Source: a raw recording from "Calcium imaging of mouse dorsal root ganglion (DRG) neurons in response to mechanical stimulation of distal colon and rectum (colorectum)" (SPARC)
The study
The authors image dorsal root ganglia (T12 to S1) still connected to the mouse colorectum, ex vivo in 32-34°C Krebs solution, to characterise how colorectal sensory neurons respond to mechanical and chemical stimuli and where in the ganglia they lie.

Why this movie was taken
It is one of many recordings made across animals, ganglia and stimuli, and was not chosen for what it shows. It films an S1 ganglion of mouse 20200206 (female, 16.7 weeks, saline group). The stimulus, read from the file name, is probably graded colorectal distension (15 to 60 mmHg); onset times are not recorded. 'lyr3' may mean a third focal layer. VGLUT2 sensory neurons express GCaMP6f (brighter when calcium rises); only a small share of a ganglion's neurons serve the colon. Top: widefield fluorescence, reduced in size. Bottom: same field, aligned, showing local rise over baseline relative to surroundings (black none, white 4%), lightly smoothed. It hides field-wide changes; movement, focus shifts or debris can also light it up, and rings or crescents are probably dust. 175 frames, 0 to 34.8 s, one in 12 kept, so brief events may be missed. Scale not recorded; the record's frame rate does not fit this file.

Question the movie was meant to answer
Do any neurons in this ganglion change their calcium signal during the recording, and if so where and when?

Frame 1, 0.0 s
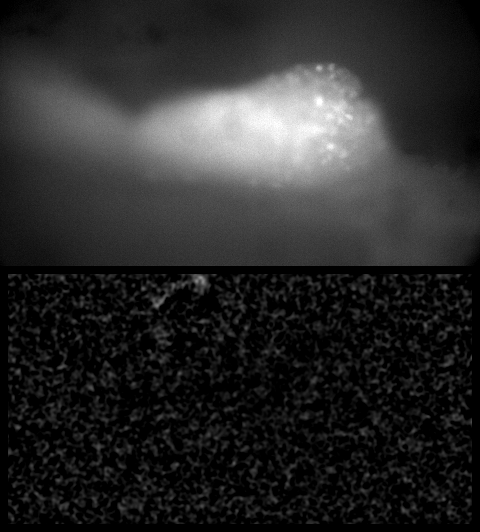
This S1 dorsal root ganglion houses the cell bodies of sensory neurons, each sending one axon branch to the periphery and another toward the spinal cord. Those serving the colorectum have endings in the gut wall. In such afferents, stretch is known to open mechanically gated channels, and if the depolarisation is large enough, action potentials travel along the axon. Spikes that invade the soma open voltage-gated calcium channels, and GCaMP6f brightens as it binds the incoming calcium. The soma is not the site of transduction but reports what its distant ending has sensed. Graded distension, the probable stimulus, would recruit low-threshold afferents first and others at higher pressure.

At this moment the ganglion appears quiet. Discrete somata are resolved mainly at its blunt end, and the rest of its swollen body glows diffusely, probably from out-of-focus neurons and axons, tapering into a nerve or root. The brightest somata need not be firing, since resting brightness also reflects GCaMP6f expression, basal calcium and focus. No soma-sized rise stands out over the ganglion in the lower map. Its one brighter streak lies outside the ganglion, near a dark smudge in the surroundings, so drifting material or movement is likelier than neuronal calcium.

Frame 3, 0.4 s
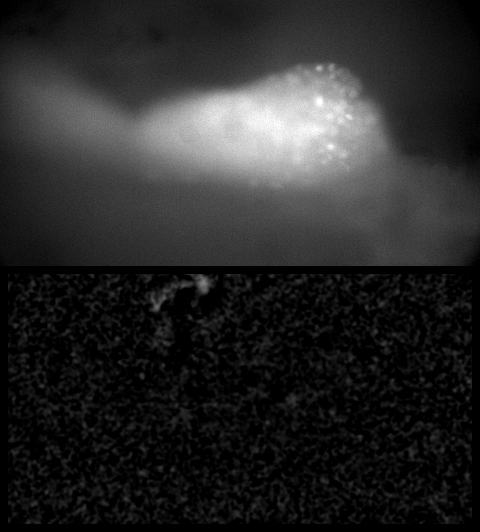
The neurons of this ganglion still appear quiet: no soma brightens clearly above its surroundings over these 0.4 s, and the resolved cell bodies at the blunt end keep their resting glow. A very faint patch in the ganglion's body, beside that cluster, barely exceeds the background speckle. A calcium transient driven by a burst of spikes would be expected to stay centred on one soma and outlast a few frames, since in other neurons GCaMP6f signals typically decay over hundreds of milliseconds, so this patch counts as a response only if it grows or persists.

The streak outside the ganglion has become slightly broader and stronger, and a darker area has opened beside it. That pairing of gain and loss beyond the somata fits material or tissue shifting in the bath, supporting the earlier reading. Quiet at this stage is compatible with an unstimulated gut, or with no colonic afferent in this focal layer being recruited yet.

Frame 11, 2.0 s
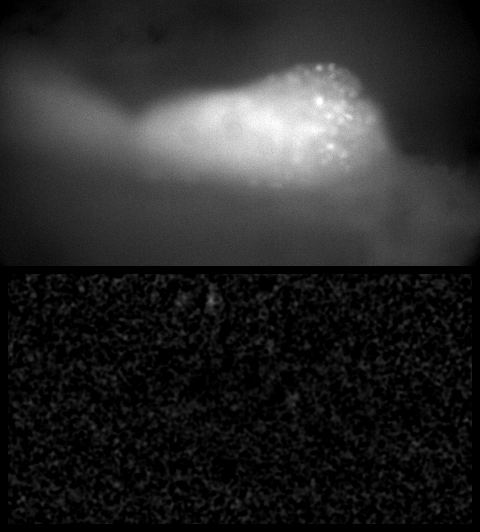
The ganglion's neurons remain largely quiet, with no soma at the blunt end brightening clearly over these 1.6 s. The exception is the faint patch in the ganglion's body beside the cluster, which stays in one place, brightens by about 1% in two small peaks near 0.6 and 1.6 s, and is weaker again by 2.0 s. It could be one out-of-focus neuron firing a few spikes, since some sensory neurons are known to fire without a stimulus. The resolved somata hold their positions throughout, so a shift of the ganglion is a poor explanation, although a very small focus change cannot be excluded. At this strength it remains a candidate rather than a response.

Outside the ganglion, the streak has broken up within a few tenths of a second, leaving a small remnant that shifts slightly toward the ganglion and now has a fainter companion. Changing shape and position fits drifting material, not calcium, which should stay fixed to a cell. No recruitment of colonic afferents is evident yet.

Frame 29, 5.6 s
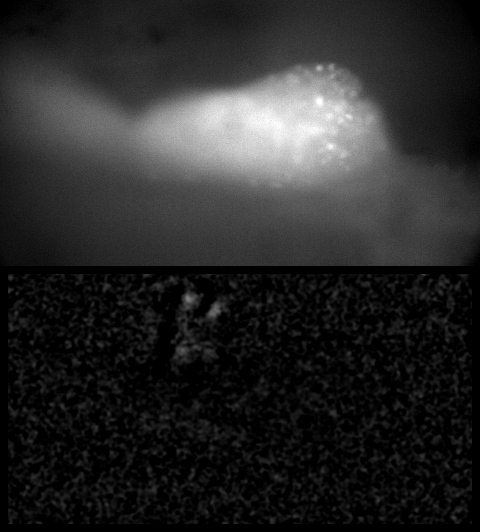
The ganglion's neurons still show no lasting calcium response over these 3.6 s, and the resolved somata at the blunt end keep their resting glow. The candidate patch beside that cluster fades in place and reaches the speckle by about 3 s. A fade over roughly a second suits a neuron clearing calcium after a few spikes, since GCaMP6f in these ganglia usually returns to baseline within 1–2 s (PMC6513768). It argues against tonic firing. Nothing marks a stimulus at this time, so this would be spontaneous activity, and the signal is weak.

The clear change lies outside the ganglion. The remnant and its companion have strengthened into two patches, and from about 3.8 s a weaker, branching glow extends toward the ganglion's margin, flanked by a dark band. Gain and loss side by side, in a shape that keeps rearranging over seconds, fit loose material or a fold of covering tissue moving, not calcium in a fixed soma. Because the glow now reaches roughly the ganglion's edge, a brightening there would need to stay on one cell to count as neuronal. Any colonic afferents in this focal layer remain unrecruited or below detection.

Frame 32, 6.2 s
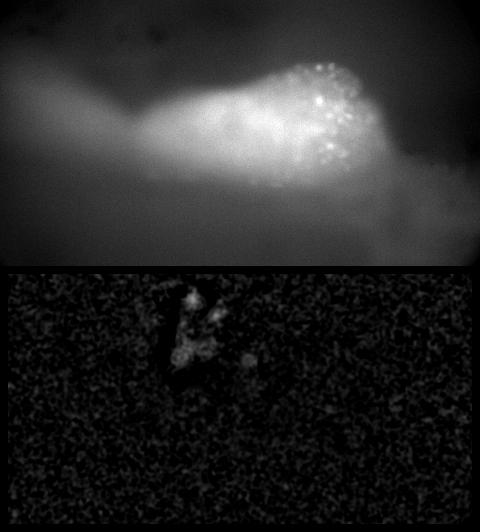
A first plausible neuronal response appears in the ganglion just as the whole organ is moved. Between 5.6 and 6.0 s the resolved somata shift together by roughly a tenth of a cell's width and do not spring back. A pull through the nerve from a gut that has just been distended would do this, although the pressure itself is not recorded. A compact, round patch just inside the ganglion's margin, on the slope between the tapering end and the resolved somata, is absent at 5.8 s, faint at 6.0 s and clearer at 6.2 s. If it is a neuron, spikes have probably invaded the soma and let calcium in, and GCaMP6f is reporting the rise. The patch is about twice as wide as the resolved somata, as expected of a cell out of focus.

The doubt is the movement itself. The branching glow outside has condensed into two lobes near the margin, still flanked by dark bands, and a tilt of the ganglion could also brighten a patch there. Staying in place while decaying would favour calcium; sliding along the margin would not. The resolved somata stay quiet.

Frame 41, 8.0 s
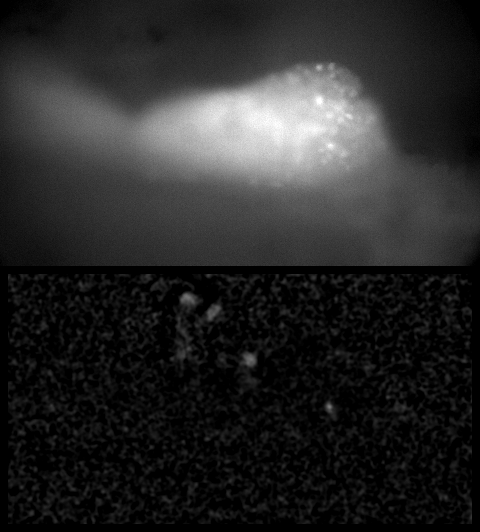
Two places in the ganglion now look like neurons with rising calcium, and both started within half a second of the ganglion's shift. The patch inside the margin has stayed put and strengthened since 6.2 s, while the moving material nearby lost its lobe at the ganglion's edge. That separation favours a neuron out of focus. A fainter glow deeper in the ganglion joins it from about 6.8 s, perhaps scattered light or a neighbouring cell. A rise lasting nearly 2 s suggests repeated spikes that bring calcium in faster than the soma clears it.

The second site is small and sharp, the size of one soma, and lies just beside a bright soma in the lower part of the resolved cluster. It is faint from 6.4 s and clear by 7.4–7.6 s, reaching about 3% over its surroundings. The bright neighbour does not brighten and no matching loss appears on its other side, so a slipping bright cell is an unlikely source. The ganglion stays displaced throughout, as it would under a held distension. In this type of preparation distension is given as 5 s pressure steps (PMC6513768), so colonic afferents recruited by a first step are the likeliest reading, with onset time inferred rather than recorded.

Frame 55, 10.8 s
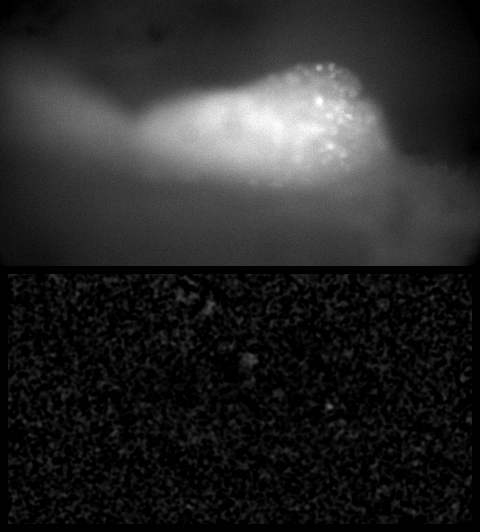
Both candidate neurons hold raised calcium while the ganglion stays displaced, without recruiting visible neighbours. By 10.6 s the broad one inside the ganglion's margin has lasted over 4 s and the small one beside the bright soma about 4 s, each staying in place. Single-spike transients should have decayed by now, so continued firing is probably balancing calcium clearance, as in a slowly adapting afferent under held stretch. The broad patch dips near 8.8 s and recovers by 9.6–9.8 s. The ganglion does not move during this swing, so a change in firing rate is possible. The deeper glow beside the broad patch weakens.

Between 10.4 and 10.6 s the resolved somata jump back together toward their starting position, nearly 5 s after they were displaced. That matches the 5 s steps used in this type of preparation (PMC6513768), so the gut has probably just been released. Both neurons are beginning to weaken by 10.8 s.

Outside the ganglion, the moving material loses its trailing glow and its two lobes dim. The broad patch outlasting much of that change favours a separate source.

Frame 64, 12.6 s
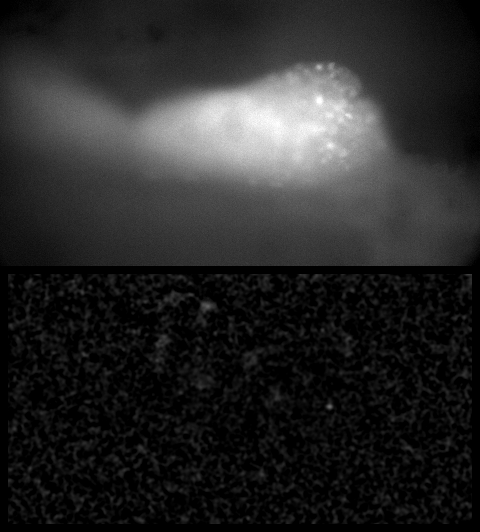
The two candidate neurons behave as afferents released and then stretched again. After the ganglion's jump back, the small site beside the bright soma fades over about a second, reaching the speckle by 11.6 s, and the broad patch inside the margin is gone by about 12.0 s. GCaMP6f in these somata usually returns to baseline within 1–2 s (PMC6513768), so the fall is as fast as calcium clearance should be, and slower than the jump itself.

At 12.0–12.2 s the somata are displaced again in the same direction, a little farther than the first time. The small site is faint at 12.4 s and distinct at 12.6 s, in the same place, and the broad patch returns weakly. A second distension step re-exciting the same endings would explain both. Shared timing also fits movement, but the sharp site is a single cell whose neighbours do not follow, which favours calcium there; the weak broad patch is less certain.

During the gap, a patch swells just outside the ganglion's margin, peaking around 11.4–11.6 s, while a diffuse glow appears along its opposite edge. Those changes do look like tissue lifting or tilting as the pull is released.

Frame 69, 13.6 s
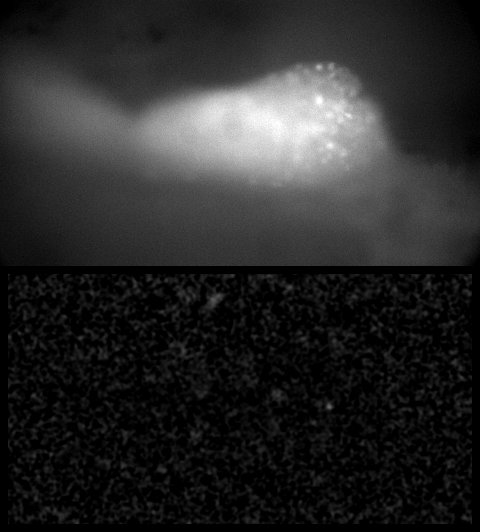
The small site beside the bright soma again behaves like a single neuron holding raised calcium: it stays sharp and fixed in every frame from 12.6 to 13.6 s, peaking near 13.2 s at about the same height as during the first displacement. Repeated spiking is the probable cause. The ganglion does not move over this second, and the bright soma next to it does not brighten, so a shifted bright cell is unlikely. A weaker, broader glow also holds its place deeper in the ganglion, between the margin and the cluster, having appeared with the second displacement, and is probably another neuron out of focus.

The broad patch at the margin is much weaker than the first time and sinks toward the speckle by 13.6 s. If it is an afferent, this second step drove it less. Outside the ganglion, material forms a streak with a dark flank at 13.0–13.2 s and largely disappears by 13.4 s. Neither interior site follows that abrupt change. A faint spot near the cluster's upper edge at 13.2–13.4 s is too brief to count as recruitment.

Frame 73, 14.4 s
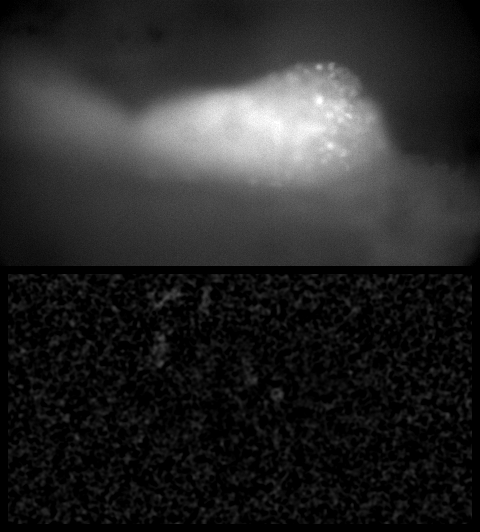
The small neuron beside the bright soma lets its calcium fall while the pull on the ganglion continues. It weakens from 13.4 s, is still faintly visible at 14.2 s and is close to baseline by 14.4 s, a decline of about a second. The somata keep their displaced position all this time, so release or movement does not explain the loss. An ending that adapts to held stretch would slow or stop firing, and a fall over about a second is what GCaMP6f should show.

The deeper site stays fixed but changes from a blurred patch into a small ring with a dark centre by 14.4 s. GCaMP6f is largely kept out of the nucleus, so a neuron with raised cytosolic calcium could look like this. However, the ring is wider than the resolved somata and only speckle-strong, so it may be noise on an out-of-focus patch, and dust can give a similar shape. Its steady position since the second displacement still suits one neuron.

A patch at the ganglion's margin at 13.8 s gives way to one just outside it, toward the tapering end, by 14.4 s, as moving tissue or material would. No new soma is convincingly recruited.

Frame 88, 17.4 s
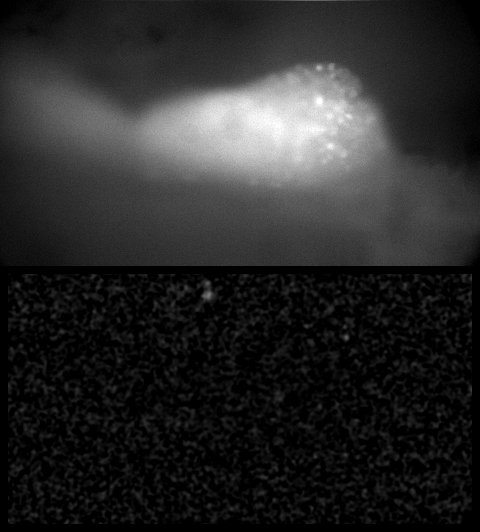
Two small, sharp sites at the blunt end brighten while the ganglion is still held in its displaced position. A spot at the blunt end's upper edge, not the one seen at 13.2–13.4 s, is faint from about 15.0 s and holds its place, clearest at 16.8–17.4 s. A second spot, several cell widths from the neuron beside the bright soma and nearer the end of the ganglion, rises at 16.2–16.4 s, peaks at 16.6–16.8 s at about 2–3% and is nearly gone by 17.4 s. Each is soma-sized, and neither begins when the ganglion moves. Brief firing in two cells is plausible, as late recruitment or spontaneous activity. Each seen once, they stay unproven. The neuron beside the bright soma remains at baseline.

The deeper site blurs again by 14.8 s, holds until about 16.4 s and is barely visible at 17.4 s. At 16.8–17.0 s the somata jump back, again nearly 5 s after being displaced, which suggests that a second distension step has ended; a neuron ceasing to fire would fade in this way.

Outside the ganglion, the glow joins into an arch around a dark gap by 16.0 s, then condenses to one bright lobe, as moving material would.

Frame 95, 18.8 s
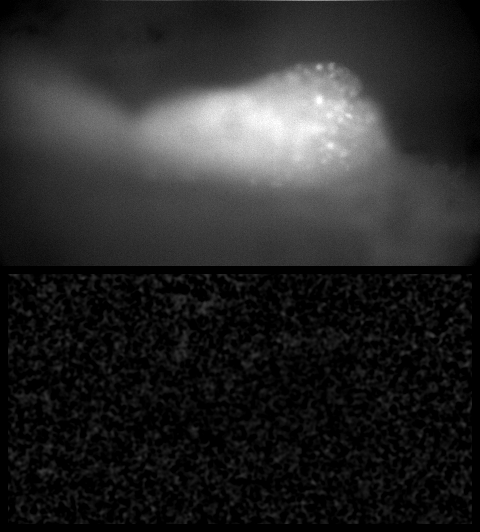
The ganglion's neurons return to near-baseline after the release, and no soma holds clearly raised calcium by 18.8 s. The small spot at the blunt end's upper edge is weaker at 17.6 s and close to the speckle from 17.8 s. It had lasted nearly 3 s without the ganglion moving, so a neuron clearing calcium fits better than a shifting edge, but the signal was weak and is not a secure response. The deeper site flickers faintly until about 17.8 s and then disappears, with no sign of renewed drive.

From 18.4 s the resolved somata are displaced once more, in the same direction and somewhat farther than before, after a pause of about 1.5 s. A third distension step is the probable cause. A very faint, diffuse band appears at the same time along the ganglion's upper margin at the blunt end. It spans many cell widths without picking out somata, so it is probably the ganglion's edge moving rather than coordinated firing.

Outside the ganglion, the bright lobe fades and spreads into weak patches by 18.8 s, as loose tissue shifting with the ganglion would.

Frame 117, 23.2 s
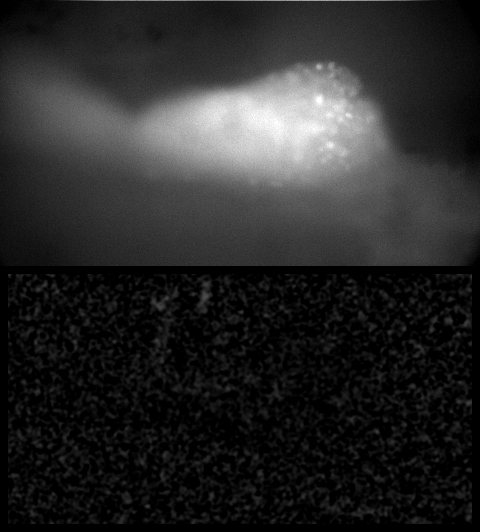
Several neurons out of focus probably respond as the ganglion is held in its third displaced position. The original broad patch inside the margin returns first, peaking near 19.2 s, and fades by about 20 s. A second broad patch, also just inside the margin but about two of its own widths nearer the tapering end, brightens from 19.6 s and is clearest near 20.0 s. These are two separate cells if they are cells. The deeper site returns by 19.4 s, and from about 20.2 s a neighbour beside it lights where a faint candidate had faded early in the recording. A weaker patch lower in the ganglion's body shows at 19.2 s and again at 20.0–20.8 s.

Most have sunk into the speckle by 21.8 s, while the somata stay displaced, so the decline suits afferents adapting to held stretch better than tissue moving back. Staggered onsets at fixed places also suit separate cells more than one shared tilt. In companion distension recordings of this ganglion at other focal depths, the marginal and deeper places light up as sharp, soma-sized spots, which supports neurons. The neuron beside the bright soma stays silent, and the resolved somata keep their resting glow.

By 23.2 s the clear signal is outside the ganglion, where loose tissue or material forms two streaks.

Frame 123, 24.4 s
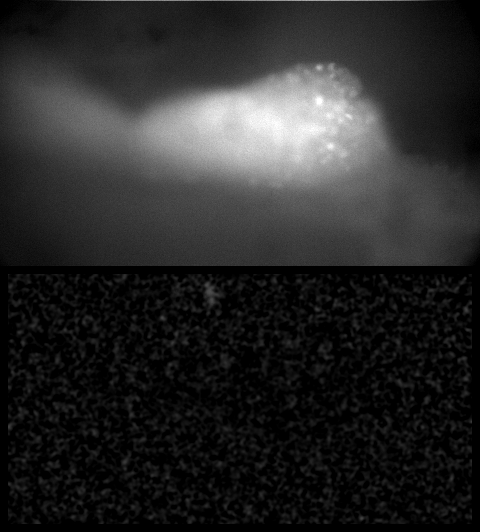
The ganglion is released again, and no neuron is securely recruited. Between 23.4 and 23.8 s the resolved somata jump back together, nearly 5 s after the third displacement. A patch appears at the ganglion's edge at 23.6 s, is strongest around 23.8–24.0 s and fades by 24.4 s. It lies beside the second broad marginal site but slightly farther out, on the steep edge of the ganglion's glow. Calcium in a neuron firing at release is possible, but an edge shifting under the pull would brighten in just this place and at this time, so movement is likelier. The deeper site fades by 24 s and does not join it.

The surroundings also point to movement. The streak trailing toward the margin strengthens by 23.4 s, just before the patch, with a dark gap between them. Both then sink into the speckle together by 24.4 s, leaving only the lobe farther from the ganglion. The resolved somata keep their resting glow, with no sign that colonic afferents among them are responding.

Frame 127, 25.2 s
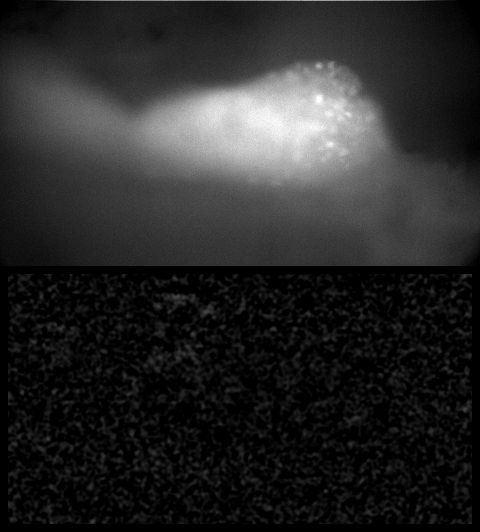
The ganglion is pulled once more, and its neurons show no new calcium response yet. Between 25.0 and 25.2 s the resolved somata shift together by about a quarter of a cell's width, the largest of four shifts in the same direction. The earlier ones came about 6.5 s apart, each lasted nearly 5 s, and each was larger than the last. Stepped distension of 15, 30, 45 and 60 mmHg for 5 s each is used in this type of preparation (PMC6513768), and a gut distended harder each time would pull its nerve in this way. The fourth and strongest step has therefore probably just begun, though pressure is not recorded here. Alignment should cancel the sideways shift but not tilt or focus changes, so rises that start exactly now need care.

Just before this, a glow appears outside the ganglion's margin by 24.6 s, becomes compact at 24.8 s, then moves toward the margin and spreads into a faint, broken band by 25.2 s. Calcium in a soma would fade in place, so this reflects loose material or covering tissue. The somata otherwise keep their resting glow.

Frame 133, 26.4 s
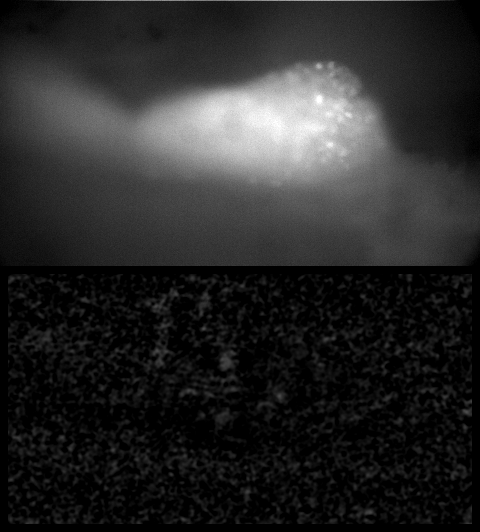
Neurons and movement both leave their mark as the ganglion takes its largest displacement. The small site beside the bright soma, silent since about 14.4 s, brightens again at 25.6–26.2 s to about half its earlier height and fades by 26.4 s. Its neighbours do not follow, and the ganglion is already still, so a brief burst in the same afferent is likely. A second tiny spot beside it at 25.6–25.8 s is too short to judge.

Three broader sites also return: the lower patch by 25.6 s, the deeper site by 25.8 s and the second marginal patch, nearer the tapering end, by about 26.0 s. They hold to 26.4 s at places used during the third displacement. Neurons out of focus, recruited with slightly different delays, would produce such staggered GCaMP6f rises. The marginal patch is still growing after the jump has ended, which favours calcium there.

Thin arcs and parallel ripples between the sites, from 25.4 s, do not. The arcs follow the rims of two dark discs that keep their place in recordings at other focal depths, so they are dust on the optics left behind by the shift. Outside, a broken streak reaches toward the margin by 26.2 s. Most resolved somata remain at their resting glow.

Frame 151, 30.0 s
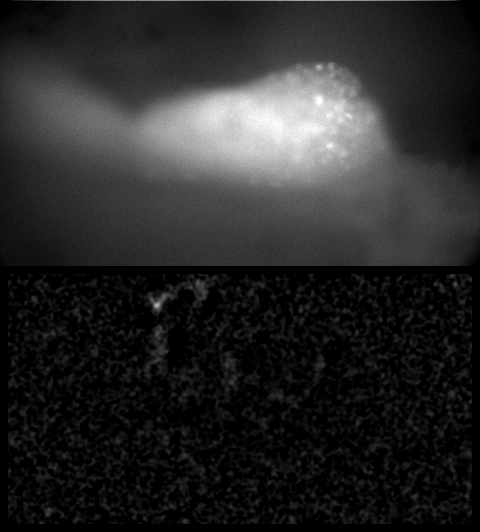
The second marginal site gives its strongest response while the ganglion is held in its farthest position. The patch peaks at 27.0–27.2 s, about 2 s after the pull began, at 3–4% over its surroundings, then weakens by 28.8 s although the somata do not move. A slowly adapting neuron out of focus would rise and sag in this way under held stretch, whereas simple displacement should hold its level. This site was weak or absent during the first two displacements and moderate in the third, so stronger stretch may recruit it more. The deeper site stays weakly raised for most of the interval, and the lower one mostly sinks.

At 29.4–30.0 s the patch looks elongated, reaching deeper into the ganglion. Its lower part joins an arc of dust, so the stretching need not mean that the source itself changed. Between 29.8 and 30.0 s the somata jump most of the way back, again nearly 5 s after displacement, and the arcs vanish with that return.

Outside, material gathers into a lobe by 28.2 s and an arch by 29.4 s, with a sharp point at the dark smudge by 30.0 s. A faint streak beside the brightest resolved soma at 29.8–30.0 s could be that cell's edge moving.

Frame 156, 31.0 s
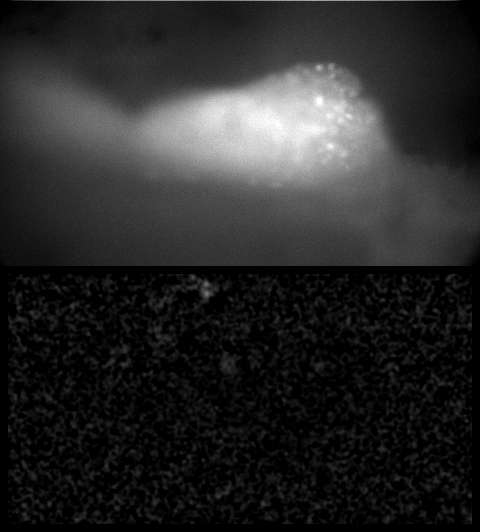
The second marginal site keeps its signal after the pull on the ganglion is mostly released. By 30.2 s the somata are most of the way back, the dust arcs have gone, and the patch is compact and round again. It holds its place to 31.0 s but is dimmer. Calcium draining from a neuron whose firing has slowed would linger like this, since GCaMP6f in these somata usually takes 1–2 s to reach baseline (PMC6513768). Tissue held out of position should have lost its glow with the jump, so calcium is favoured. The ganglion still creeps slightly during this second, so a small focus change remains possible.

Outside, the material's bright point and the streak reaching the margin fade by 30.8 s, the dark gap fills in, and only the farther lobe remains. The patch outlasts this change, so that material alone does not explain it.

Beside the brightest soma, the streak becomes a small spot at 30.2 s and is only faintly visible by 30.6–31.0 s. That flicker near the speckle is not secure recruitment.

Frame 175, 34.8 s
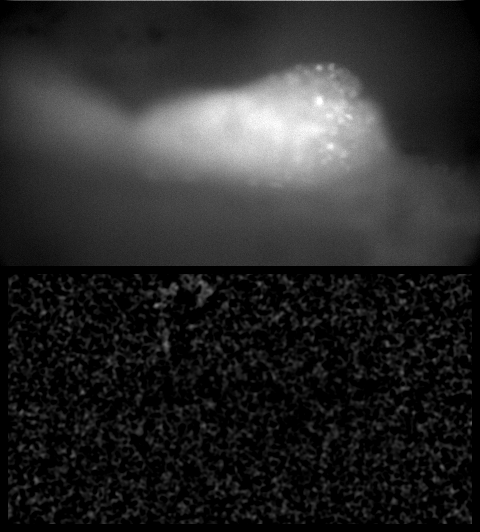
The recording ends with the ganglion released and its neurons near baseline. The second marginal patch, compact at 31.0 s, has sunk into the speckle by 31.6 s, about 1.5 s after the jump back, as a neuron clearing calcium would. Faint flickers near this site and the brightest soma at 33.6 s do not last, the resolved somata keep their resting glow, and the ganglion makes no further jump.

Outside, material forms an arch around a dark gap with a streak trailing toward the margin at 32.8 s, loses most of the streak, then regains it at 34.8 s. It rearranges without any further jump of the ganglion, so it is not simply a copy of the stretch. The stronger speckle at 34.8 s spans the whole field, so it is noise rather than neuronal activity.

Over the whole movie, the small site beside the bright soma is the most secure neuron, and the two marginal sites and the deeper one are probable neurons out of focus. Their activity clusters in the four periods of displacement, so they are probably colonic afferents. Others could have fired outside this focal layer, or too weakly or briefly to detect.

